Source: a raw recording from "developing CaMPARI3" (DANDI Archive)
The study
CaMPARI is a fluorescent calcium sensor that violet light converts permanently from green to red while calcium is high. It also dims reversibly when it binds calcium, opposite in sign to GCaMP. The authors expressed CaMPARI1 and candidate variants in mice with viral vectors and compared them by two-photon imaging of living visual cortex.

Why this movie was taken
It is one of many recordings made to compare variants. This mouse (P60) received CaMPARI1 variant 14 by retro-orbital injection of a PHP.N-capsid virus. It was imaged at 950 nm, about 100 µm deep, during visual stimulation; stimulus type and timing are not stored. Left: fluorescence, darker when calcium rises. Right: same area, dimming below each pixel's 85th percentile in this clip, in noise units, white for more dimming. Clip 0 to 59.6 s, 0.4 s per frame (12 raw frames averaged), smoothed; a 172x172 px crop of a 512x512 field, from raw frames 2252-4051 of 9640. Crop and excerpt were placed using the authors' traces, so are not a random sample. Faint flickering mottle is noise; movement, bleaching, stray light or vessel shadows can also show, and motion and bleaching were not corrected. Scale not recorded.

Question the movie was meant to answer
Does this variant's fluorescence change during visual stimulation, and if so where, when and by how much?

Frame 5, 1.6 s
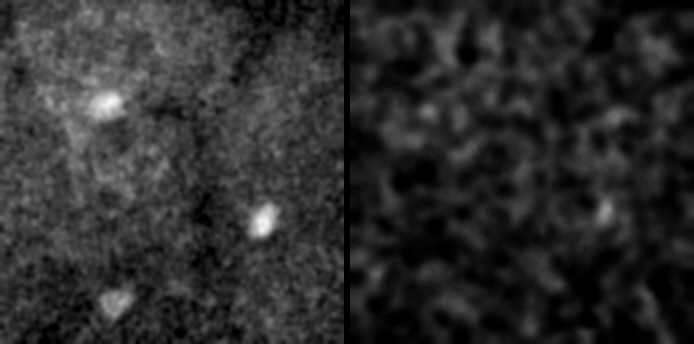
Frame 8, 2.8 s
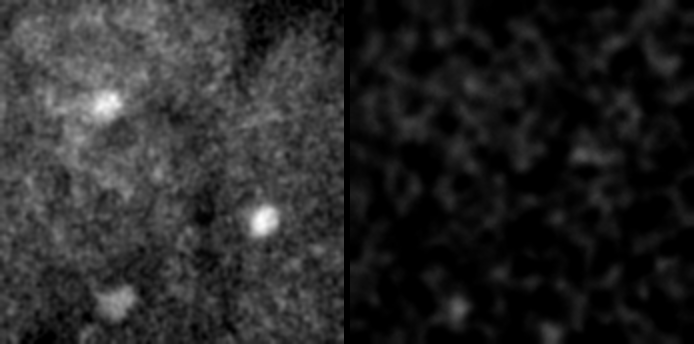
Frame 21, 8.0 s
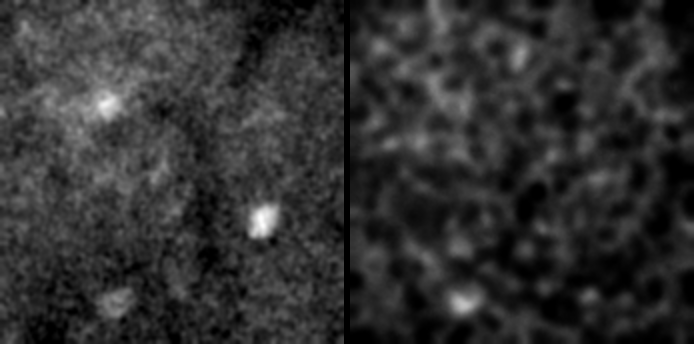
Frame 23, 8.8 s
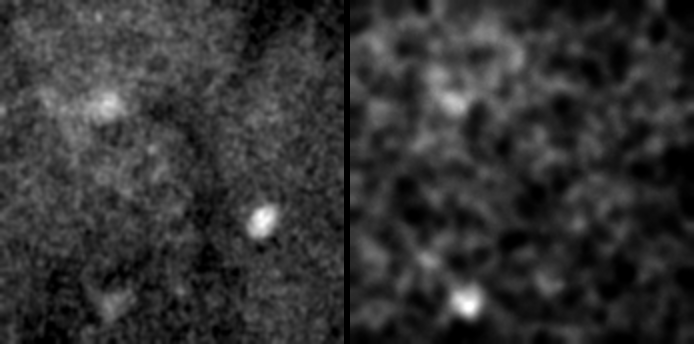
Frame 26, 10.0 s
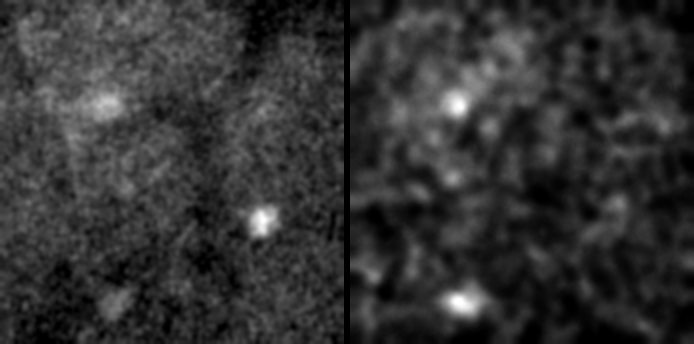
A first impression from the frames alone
Candidate 8 to 9 s cadence in the dimming episodes. Seen: haze dims near 1.6-2, 8-10, 16.8 (weak), 25.2-25.6, 33.6-34 and very weakly at 43.2 s. The upper soma is low near 10, 18, 26 and 34.8 s, each roughly 8 to 9 s apart. The lower soma starts to fall at 6.4 s and again at 32.4 s, and the upper soma's two largest events are about 25 s apart, near three such intervals. Inference: a repeated visual stimulus with different responses per presentation (tuning) would look like this and would partly answer whether responses are visual. The notes considered only a 2.4 s rhythm. Against it: extra bouts at 22.8, 27.6 and 48 s, little at 51 or 59 s, and I chose the period after seeing the data.

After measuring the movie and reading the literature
No clear 8-second rhythm in these dimmings
The brain tissue really does dim in bouts, but in this one-minute clip no regular 8 to 9 second beat can be shown, and hints of an 8-second beat in other recordings come mainly from two movies where light from the stimulus screen could explain it.

What cannot be tested comes first. There is no stimulus log, the other 260 s of this recording were not available, and eight grating directions would take about 64 s, longer than the clip. Stimulus locking and tuning are therefore open. No source paper was found.

The dimming bouts are real. Seven of nine windows fall in 62 to 64 of 64 blocks, by 1.4 to 4.3%. Of the reader's six haze bouts, the one at 25 s is at chance (32 of 64 blocks) and the one at 43 s is weak, while bouts set aside at 23, 28 and 48 s are at least as strong as some that were counted. Brighter tissue loses more, lateral shift is under a third of an enlarged pixel, and the baseline rises. At 8 to 10 s the bright right soma loses about 2 units and the haze about 7, which a laser-power dip would not give. In four other bouts that soma does fall, so a shared optical part is possible; focus and blood were not measured directly. That the dimming is calcium is inference.

The cadence is not shown. None of four traces exceeds red noise at 8 to 9 s, though haze and upper soma are marginal (p 0.07 and 0.08). The haze period that stands out is 6.25 s, and a 17.6 s autocorrelation peak is compatible with two cycles. Nine troughs together have no preferred phase. A rhythm of 2 SD would have been caught in 98% of trials, one of 0.5 SD in 30%.

An 8 s stimulus is nonetheless likely. A CaMPARI1 study with the same imaging settings showed eight directions five times, 4 s grating plus 4 or 8 s gray; the shorter version fits these 321.3 s files as 40 cycles of 8.03 s (inference). Yet only 2 of 5 other movies have excess power there. Event locking is strong in the V9 and V16 movies, where the drops scale little with brightness and the brightest cells do not fall, so screen light may explain it. The three other V14 movies are inconclusive (p 0.06 to 0.28). V14 haze aligns at 8.10 s (p 0.023), but all six movies give 0.083.

The likeliest account, about 60%, is coherent neuropil activity, partly independent of the stimulus, as already described in mouse visual cortex, with single-cell events on top. Excerpt choice favours large dips, and the right panel's baseline favours early bouts. The decisive test is folding the full recording at 241 frames. Interest is low: confirmation would recover a routine protocol.

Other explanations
1. Stimulus-driven with tuning (the reader's). About 22% as main cause.
For: a likely 8.03 s cycle. A CaMPARI1 visual-cortex paper with the same 950 nm, 30 frames/s and 512x512 used 8 directions x 5, 4 s grating plus 4 or 8 s gray; 4 s gray makes 320 s and 9640 frames last 321.3 s = 40 x 241 frames (inference). Haze of the four V14 movies aligns best at 8.10 s (p=0.023 over 7.5-9.5 s). Marginal 8-9 s power here.
Against: four of four sharp haze drops here have scattered phases (2.5, 0.5, 6.1, 4.0 s; R=0.13). Haze after either assumed onset is unchanged (+0.24 +/- 0.64%, +0.14 +/- 0.60%). The three other V14 movies do not lock reliably by events. All six movies aligned: p=0.083. Tuning: eight directions take ~64 s, longer than the clip.
2. Spontaneous with no stimulus part at all. About 8%. For: irregular timing. Against: locking hints elsewhere.
3. Optical or tissue artefact (axial movement, blood absorption, laser power). About 10%. For: field-wide falls, right soma included in four bouts, and fine-texture loss, which small defocus could also give. Against: right soma nearly spared at 8-10 s; right-soma width does not grow in 5 of 6 bouts. Axial movement and blood were not measured directly. Added screen light is opposed here by brightness scaling, but is a serious rival in the V9 and V16 movies, where drops hardly scale with brightness in V9 and weakly in V16 and the brightest somata do not fall.
4. A true 8.5-9 s rhythm. Below 5%: pooled p=0.42-0.72 at 8.6-9.0 s.

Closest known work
Nearest for the biology: PMC5519560 (passages read). Mouse visual-cortex neuropil responds to gratings and also shows stimulus-independent changes coherent to at least 200 um, stronger in light anaesthesia. Same: shared haze bouts. Differs: OGB and GCaMP6s. Left as new: only that a negative-going CaMPARI1 variant given systemically shows such bouts.
Nearest for the protocol: PMC9871923 (passages read). CaMPARI1 and CaMPARI2, same imaging settings, 8 directions x 5, negative tuned responses (Figure 4). Differs: published sensors, local injection; no haze cadence in the passages read.
PMC6202339 (passages read): CaMPARI2, 4 s grating plus 8 s blank; a 12 s cycle was not seen here (pooled p=0.54).
PMC10213453 (passages read): visual responses after retro-orbital AAV-PHP.eB GCaMP7s; different sensor and capsid.

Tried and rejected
Rejected: 12 and 12.03 s cycles; lateral movement and bleaching; simple laser-power dip for the 8-10 s bout.
Mixed or against the 8.03 s idea: six-movie common phase p=0.075 at 8.03 s and 0.225 at 8.0 s; 0.026 without the main movie. Six-movie event locking p=0.011-0.095 by threshold. Loosest threshold picks 4.3 s, not 8 s. At 1.0-10 s of scanning other periods also scored (pointwise best 4.0 s). Trough phases split between V14 and V9/V16 movies.
I looked at the traces with 8 s lines before fixing 8.03 s and tried several periods, thresholds and groups, so these p values are optimistic.
Processing: 12-frame averaging and 0.4 s smoothing make noise look like short swells but impose no 8 s period, and field-wide noise of 1-4% in 62-64 of 64 blocks is not expected. The right panel's 85th-percentile baseline with a rising trace exaggerates early bouts and hides late ones, which helps explain why 48 s looked small. The excerpt was chosen for its clearest dip, so dip size is not typical, in any of the six movies.

